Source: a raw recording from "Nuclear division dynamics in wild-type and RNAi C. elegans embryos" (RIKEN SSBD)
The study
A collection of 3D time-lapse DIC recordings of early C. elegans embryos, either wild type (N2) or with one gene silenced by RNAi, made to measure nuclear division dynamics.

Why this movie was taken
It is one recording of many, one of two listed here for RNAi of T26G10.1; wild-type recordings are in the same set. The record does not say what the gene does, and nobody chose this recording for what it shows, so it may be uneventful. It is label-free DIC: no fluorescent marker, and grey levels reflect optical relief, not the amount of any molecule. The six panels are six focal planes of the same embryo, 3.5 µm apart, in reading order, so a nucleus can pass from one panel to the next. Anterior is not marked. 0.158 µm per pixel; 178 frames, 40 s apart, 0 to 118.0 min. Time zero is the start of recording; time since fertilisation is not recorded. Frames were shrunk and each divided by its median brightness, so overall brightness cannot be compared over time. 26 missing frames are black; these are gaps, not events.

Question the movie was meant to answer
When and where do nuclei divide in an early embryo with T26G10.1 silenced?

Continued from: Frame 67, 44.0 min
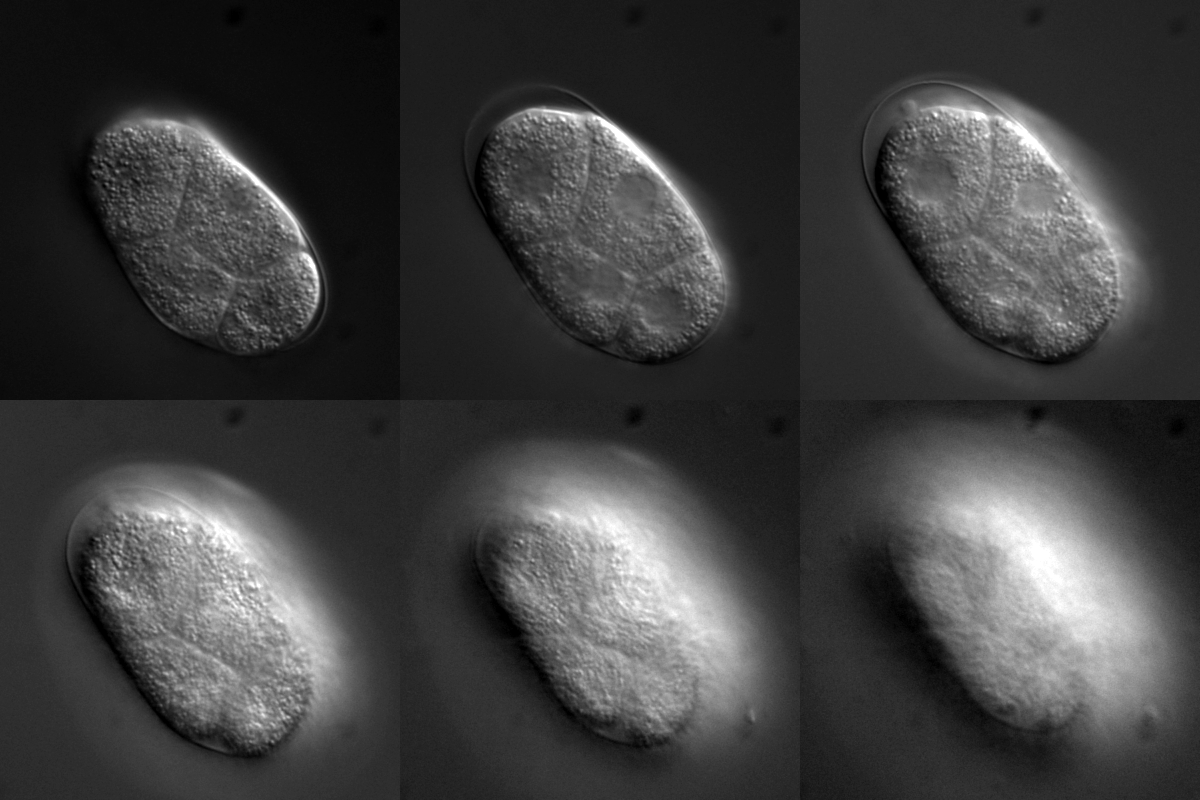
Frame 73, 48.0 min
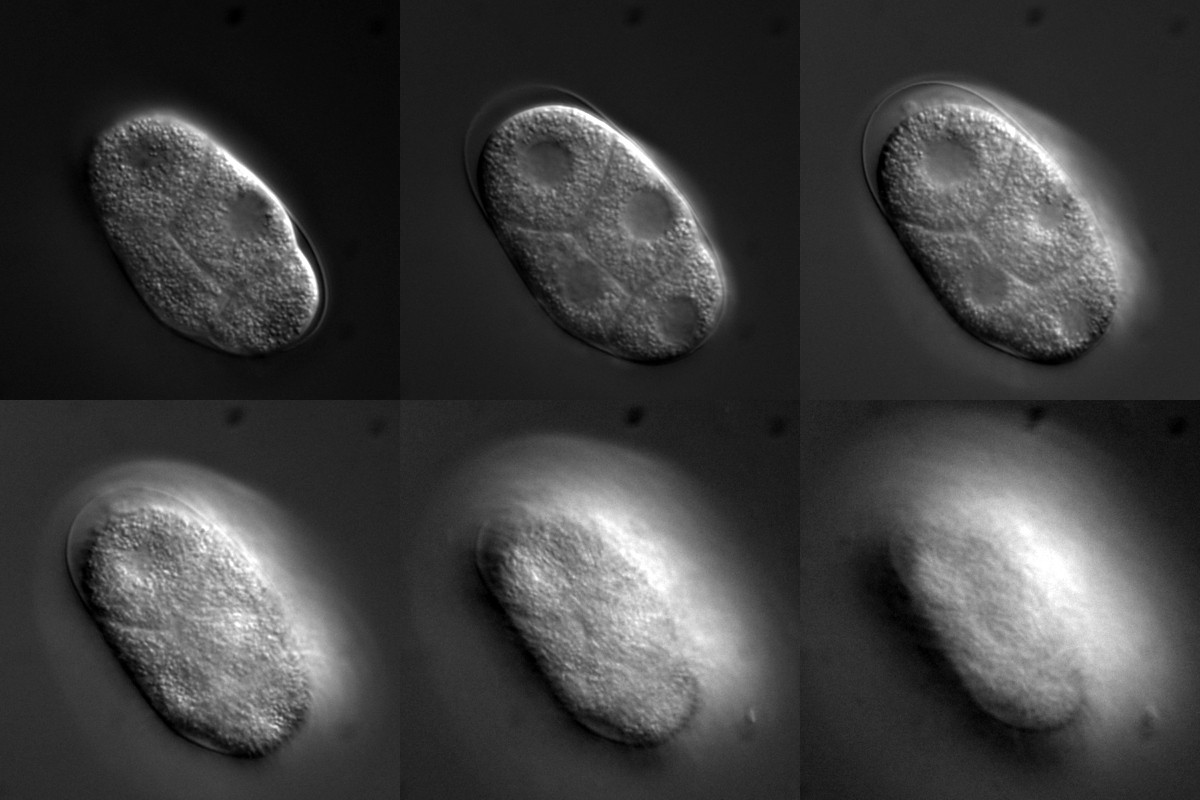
All four cells are now in interphase, with nuclei re-forming and swelling as the embryo settles into the wild-type rhomboid arrangement. The ABa and ABp nuclei, already distinct, become large discs spanning several focal planes. EMS and P2 follow: from about 44.7 min their vague clearings sharpen into bounded but smaller nuclei, one in each cell, so P1's apparent double nucleus has not been passed on in any visible form. This supports rebuilt envelopes that import protein and exclude granules, and keeps the AB daughters ahead. No nucleus has broken down.

The cells also shift without dividing. ABa rounds out to fill the anterior pole while the ABa–ABp membrane, which ran nearly lengthwise, tilts across the embryo, as if ABp is still moving posteriorly over EMS. The ABp–P2 cleft deepens by about 46 min and then broadens, but the cells stay in contact. Cortical tension, adhesion and the confining shell probably drive this.

If AB's daughters keep roughly the 16 min cycle seen earlier, they should furrow near 53 min. The arrangement and order of the four cells look normal.

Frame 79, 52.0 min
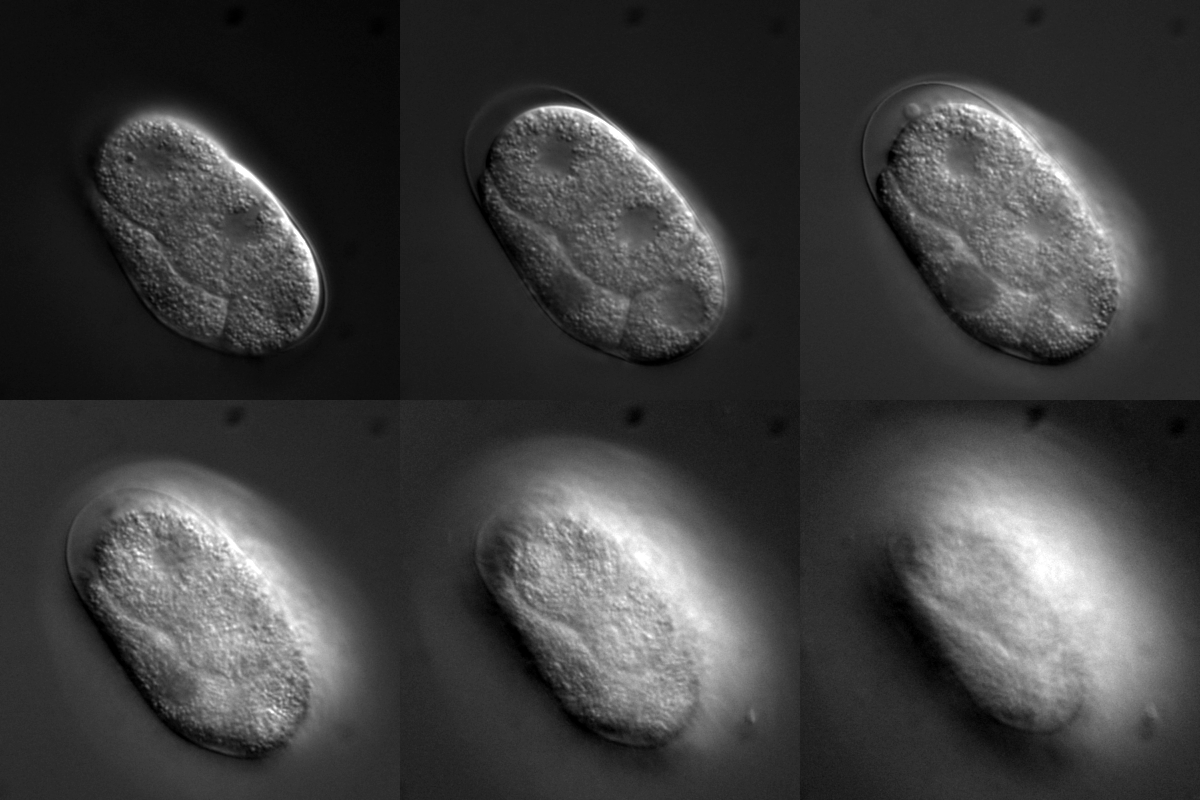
ABa and ABp appear to be entering mitosis together, while EMS and P2 keep their nuclei. Both AB-daughter nuclei are broad, bounded discs at 48.0 min. From about 50.7 min they lose their crisp rims, and by 52.0 min only smaller clearings with ragged edges remain as granules crowd inward. This fits envelope breakdown and early spindle assembly, although the spindles are unresolved. Neither cell has furrowed. The AB lead thus carries into another cycle, probably through inherited differences in cell-cycle regulators, and my estimate of furrowing near 53 min remains plausible.

EMS stretches along the ventral flank as its border with the AB daughters becomes smoother and more nearly lengthwise, consistent with these cells settling over it. The EMS–P2 membrane also sharpens. The ABa–ABp membrane becomes hard to see, probably because it tilts out of a favourable DIC orientation; fusion is unlikely, since two clearings persist. No RNAi effect is evident.

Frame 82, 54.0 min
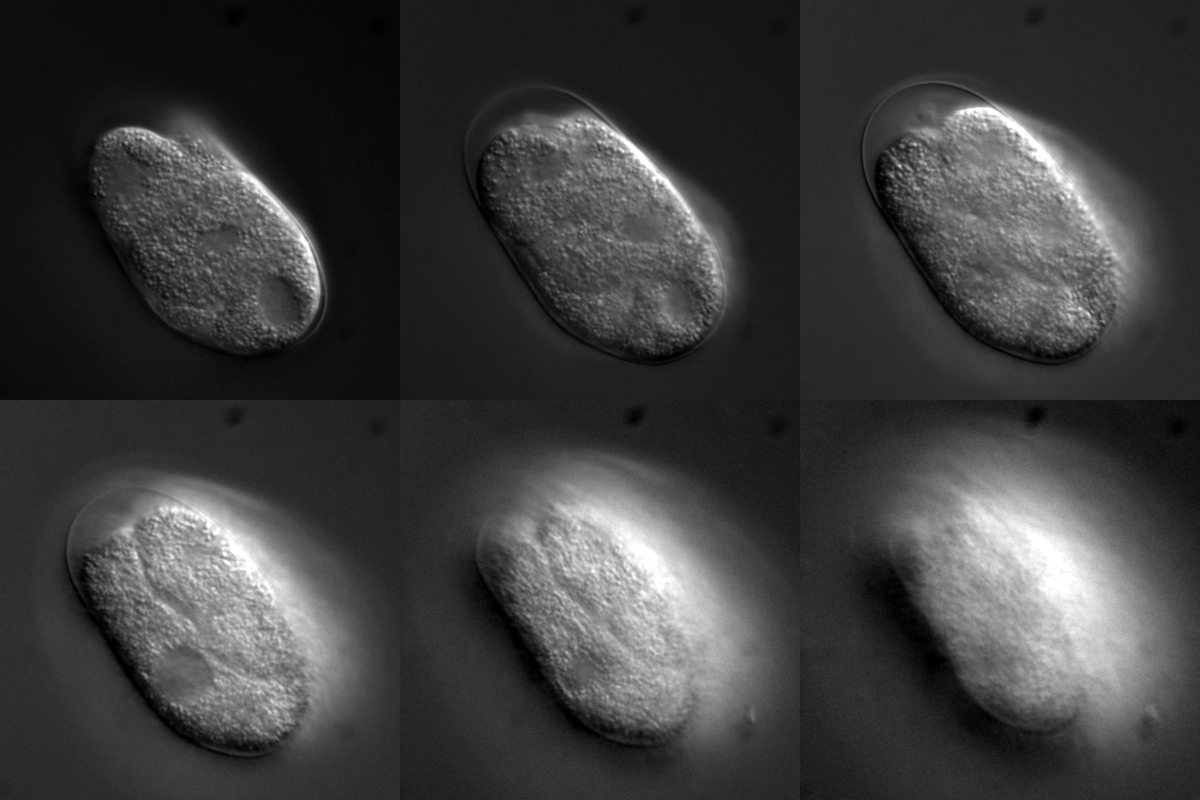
The embryo rolls about its long axis as the AB daughters pass through mitosis, and ABa has probably begun cytokinesis. Between 52.7 and 53.3 min, P2's nucleus moves into the shallowest plane while EMS's sinks, reaching the fourth plane as a crisp disc. Their opposite shifts indicate whole-embryo rotation rather than independent nuclear migration. The AB spindles, probably lengthening left-right along the embryo's compressed depth, may force the roll to gain room. Cortical force is another candidate: in the earlier AB division a constricting cytokinetic ring can turn the whole cell toward its long axis (PMC11194556), and dividing ABa and ABp carry chiral cortical flows (PMC7394549). Neither spindles nor myosin can be seen here.

By 54.0 min, ABa's previously rounded anterior surface carries a notch in several planes, close to my predicted 53 min, and is probably an actomyosin furrow. The lengthwise boundary behind it has EMS's nucleus directly on one side in the fourth plane, so much of it is the AB–EMS contact turned into view. ABp's furrow is not clear. EMS and P2 retain bounded nuclei, so the AB lineage still leads, with no evident RNAi defect.

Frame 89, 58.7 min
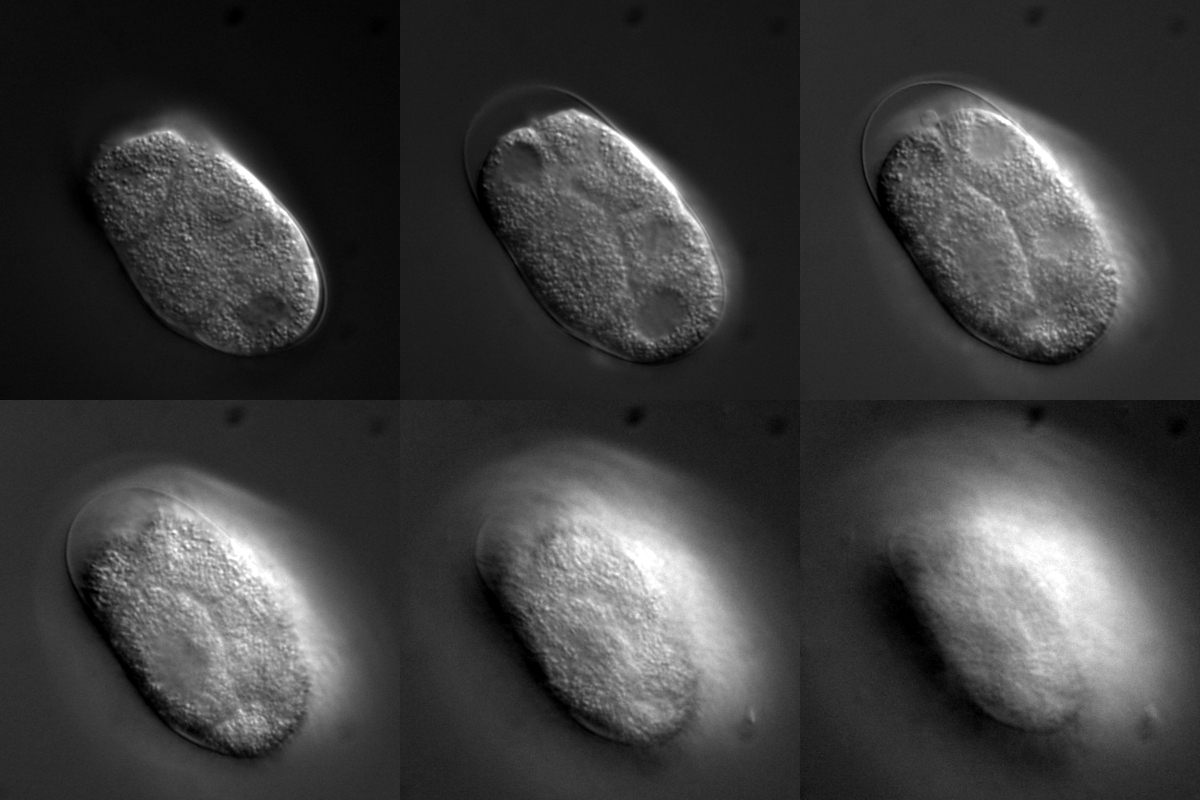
ABa completes or nearly completes its division, and its two daughters return to interphase while EMS heads into mitosis. The anterior notch becomes a membrane by 55.3 min, and by 57.3–58.7 min two separate nuclei lie in the anterior cells, one shallower than the other, as expected from a largely left-right division. A third small, bounded nucleus appears beside the dorsal flank, ahead of P2, and is probably one ABp daughter; I cannot place its sister, so the six-cell stage is likely but not fully shown.

EMS's nucleus swells, keeps its rim through about 57.3 min, then becomes a ragged, lengthwise clearing at 58.7 min. That suggests envelope breakdown and perhaps spindle assembly along the long axis; in wild type, P2's Wnt and Src signals orient this spindle. P2 keeps a bounded nucleus, preserving AB-before-EMS-before-P2 order. No RNAi defect is evident.

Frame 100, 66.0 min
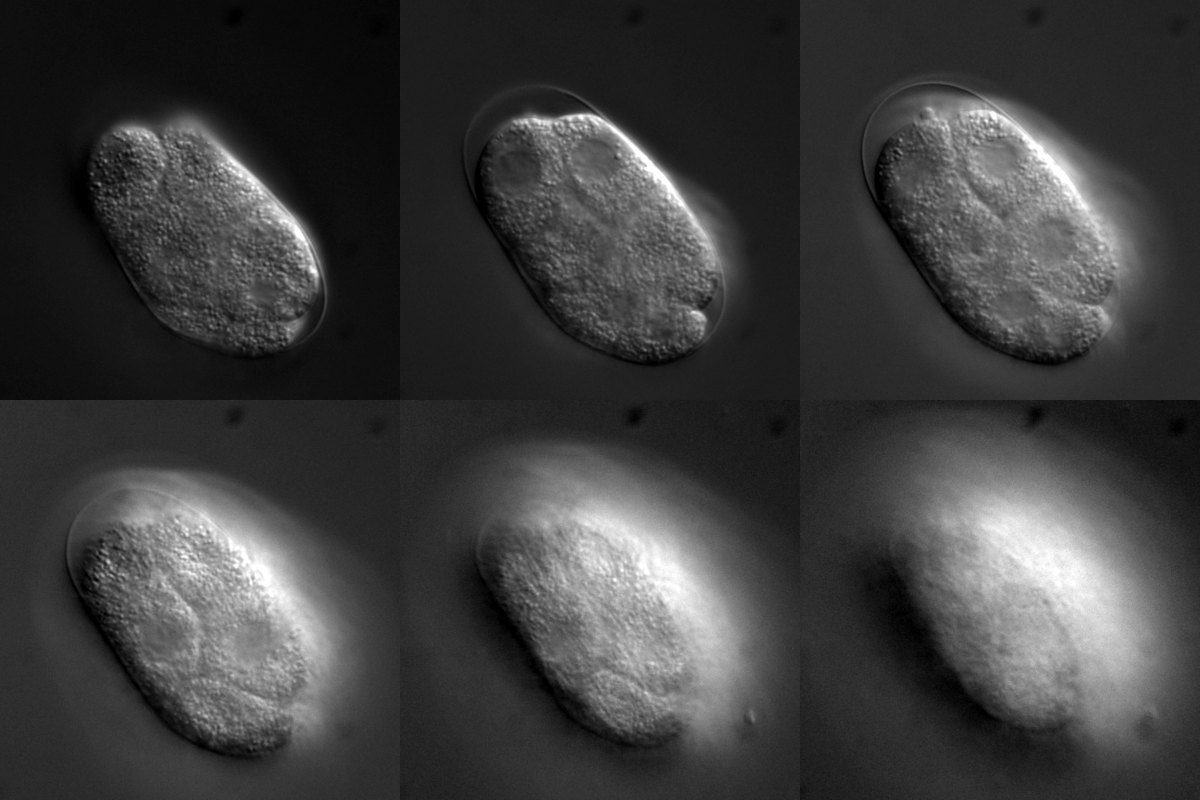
EMS completes or nearly completes cytokinesis, probably making anterior MS and posterior E, while P2 follows it into mitosis. EMS's ragged clearing stretches lengthwise at 60.0 min, as expected for anaphase. By 62.0–62.7 min a new membrane crosses the cell, with smooth areas on either side that become more nucleus-like by 66.0 min. This lengthwise division supports the spindle orientation I inferred; in wild type it lets P2's signals make the E fate differ from MS.

P2's nucleus stays distinct through 62.7 min, fades at 63.3 min and is no longer a clear disc by 66.0 min. Its apparent envelope breakdown therefore lags EMS's by roughly 5 min, extending the lineage order. A sharp cleft now cuts the posterior dorsal flank, and in the shallowest plane a fine membrane already runs from it across the posterior end. It may be P2's furrow, but P2's contact with its neighbours, deepened by mitotic rounding, remains possible.

The ABa daughters round apart at the anterior notch, their nuclei large and intact, perhaps approaching mitosis. No RNAi defect is evident.

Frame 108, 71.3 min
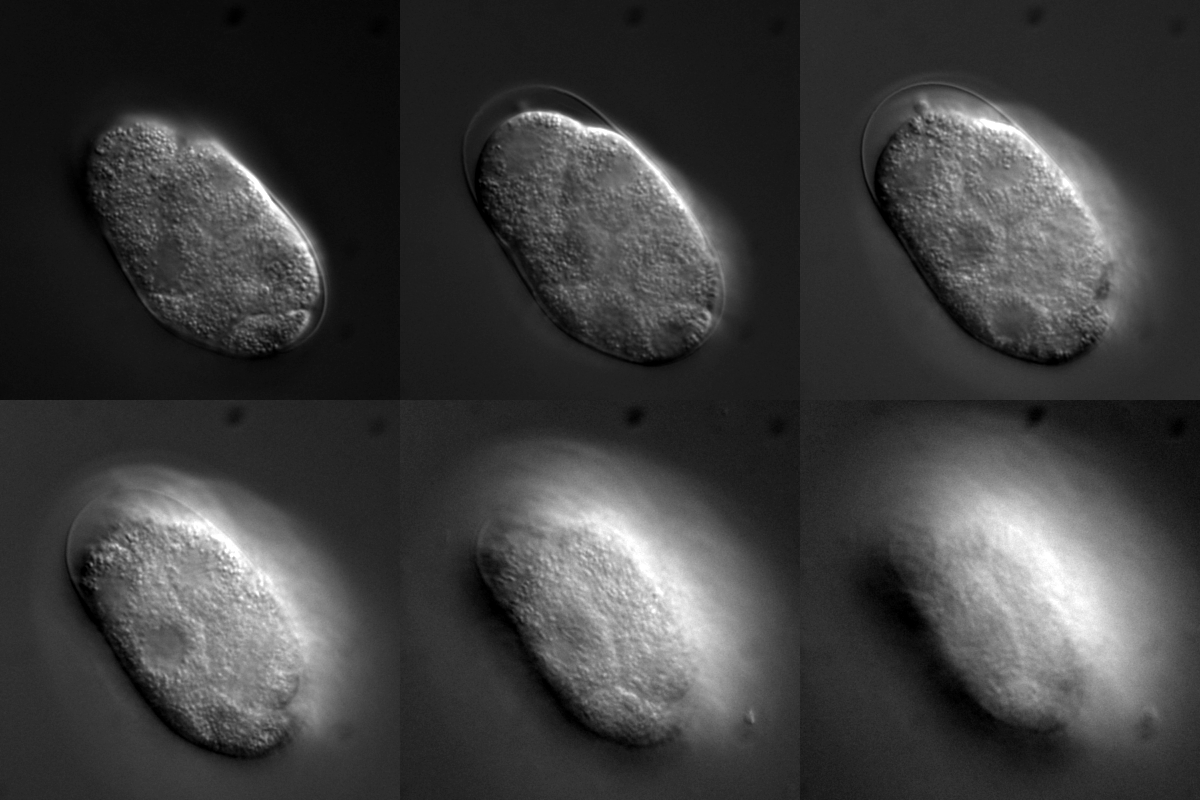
The AB granddaughters enter their next mitosis while P2 probably finishes dividing into C and P3, which would bring the embryo to about eight cells. The two ABa daughters keep large, sharply bounded nuclei at 66.7 min. Those nuclei fade by 69.3 min, and by 71.3 min only ragged clearings remain, fitting envelope breakdown. An ABp daughter's nucleus on the dorsal side, still crisp at 67.3 min, is lost by about 70 min, suggesting near-synchrony, although its sister is not resolved. With ABa's last furrow near 54 min, the AB cycle is running at about 18 min or slightly more.

The membrane from the posterior dorsal cleft persists, and by 71.3 min it bounds a small lens-shaped profile at the posterior end, favouring P2 cytokinesis over a contact deepened by rounding. The daughters' nuclei cannot be assigned confidently.

MS, by contrast, retains a round nucleus, now clear in a shallower plane as well, probably through swelling plus a small shift. It remains in interphase, as expected from its later birth. No RNAi defect is evident.

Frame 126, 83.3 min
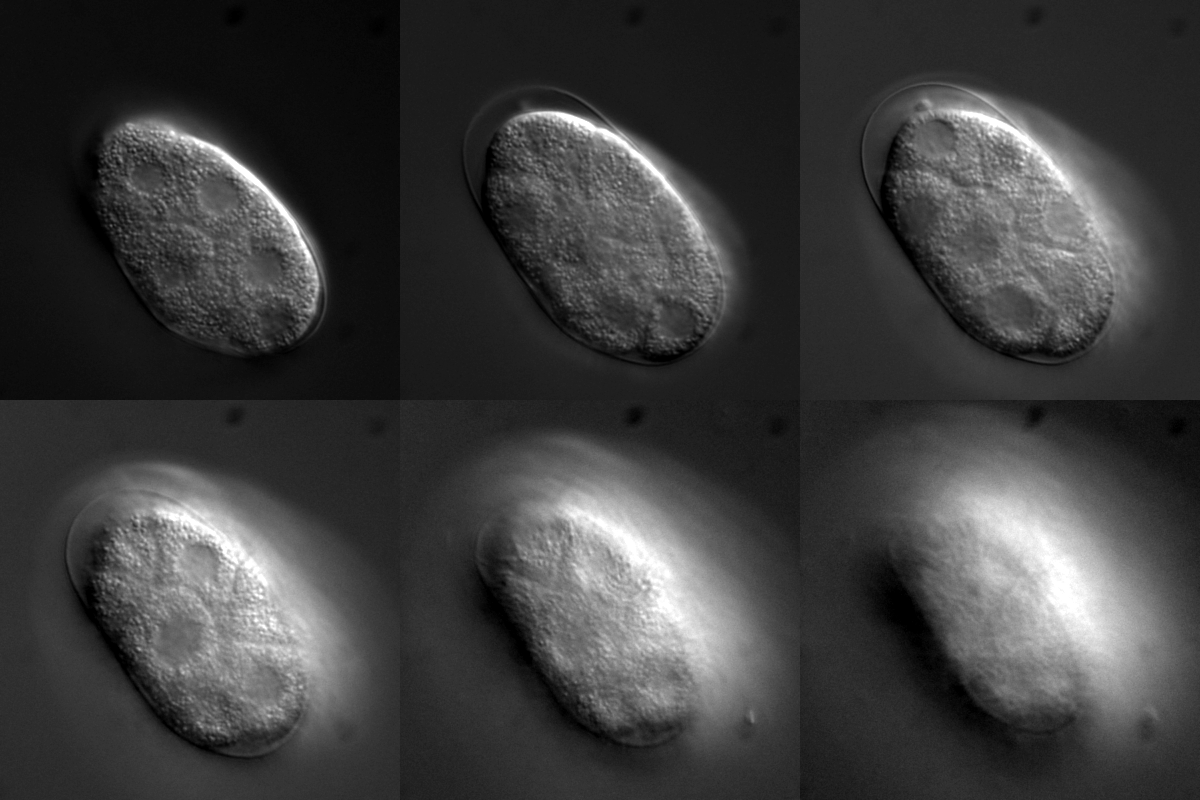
The AB lineage completes another round of division, from four cells to probably eight, taking the embryo to about twelve cells while MS and E probably remain in interphase. At 73.3 min, the AB cells bulge apart with notches at the anterior end and along the dorsal flank, fitting cytokinesis. By 79.3 min the surface is smooth again and new membranes separate small, granule-free nuclei, which probably reflects mitotic rounding giving way to renewed cell contact. More nuclei are distinct in the shallowest plane by 83.3 min, consistent with their regrowth, though I cannot count every cell. Since the previous AB furrows appeared near 54 min, this cycle took roughly 19 min, slightly longer than the last.

The large mid-embryo nucleus, probably MS, and a swelling nucleus behind it, probably E, still have clear rims, so neither shows envelope breakdown. A membrane now divides the posterior end beside a bounded nucleus, strengthening the case that P2 finished dividing, although C and P3 cannot be assigned. No RNAi defect is evident.

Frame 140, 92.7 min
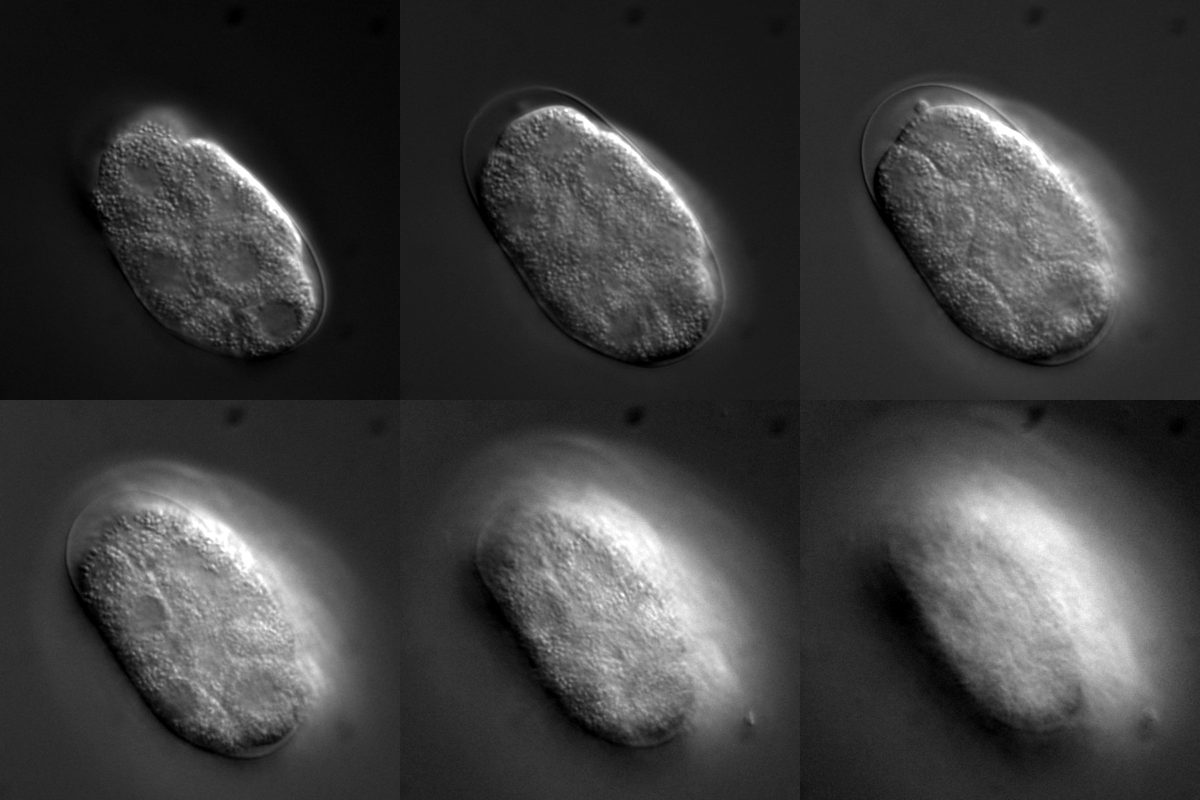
MS and then E have probably divided, and the AB cells are now entering their next mitosis. The large mid-embryo nucleus I assigned to MS keeps its rim through 84.7 min and is gone by 85.3 min, leaving a granule-poor band across the cell. The swollen nucleus behind it, probably E's, is still bounded at 86.0 min and lost by 87.3 min, so MS leads E by about 1 to 2 min. By 88–91 min, smaller nuclei and new curved membranes occupy this region, consistent with cytokinesis and envelope reassembly, though I cannot pair every daughter with its parent.

Anterior cells bulge apart at a notch by 88.0 min, while large AB nuclei are still visible through 91.3 min, so the notch probably began as pre-mitotic rounding rather than a furrow. By 92.7 min most anterior nuclei have blurred into ragged clearings, suggesting envelope breakdown. With the last AB furrows near 73 min, another round would follow a cycle of roughly 20 min.

Two posterior nuclei now part company: a deeper one, probably C's, blurs from about 91.3 min, while a shallow one, probably P3's, stays sharply bounded at 92.7 min. Division remains asynchronous, and no RNAi defect is evident.

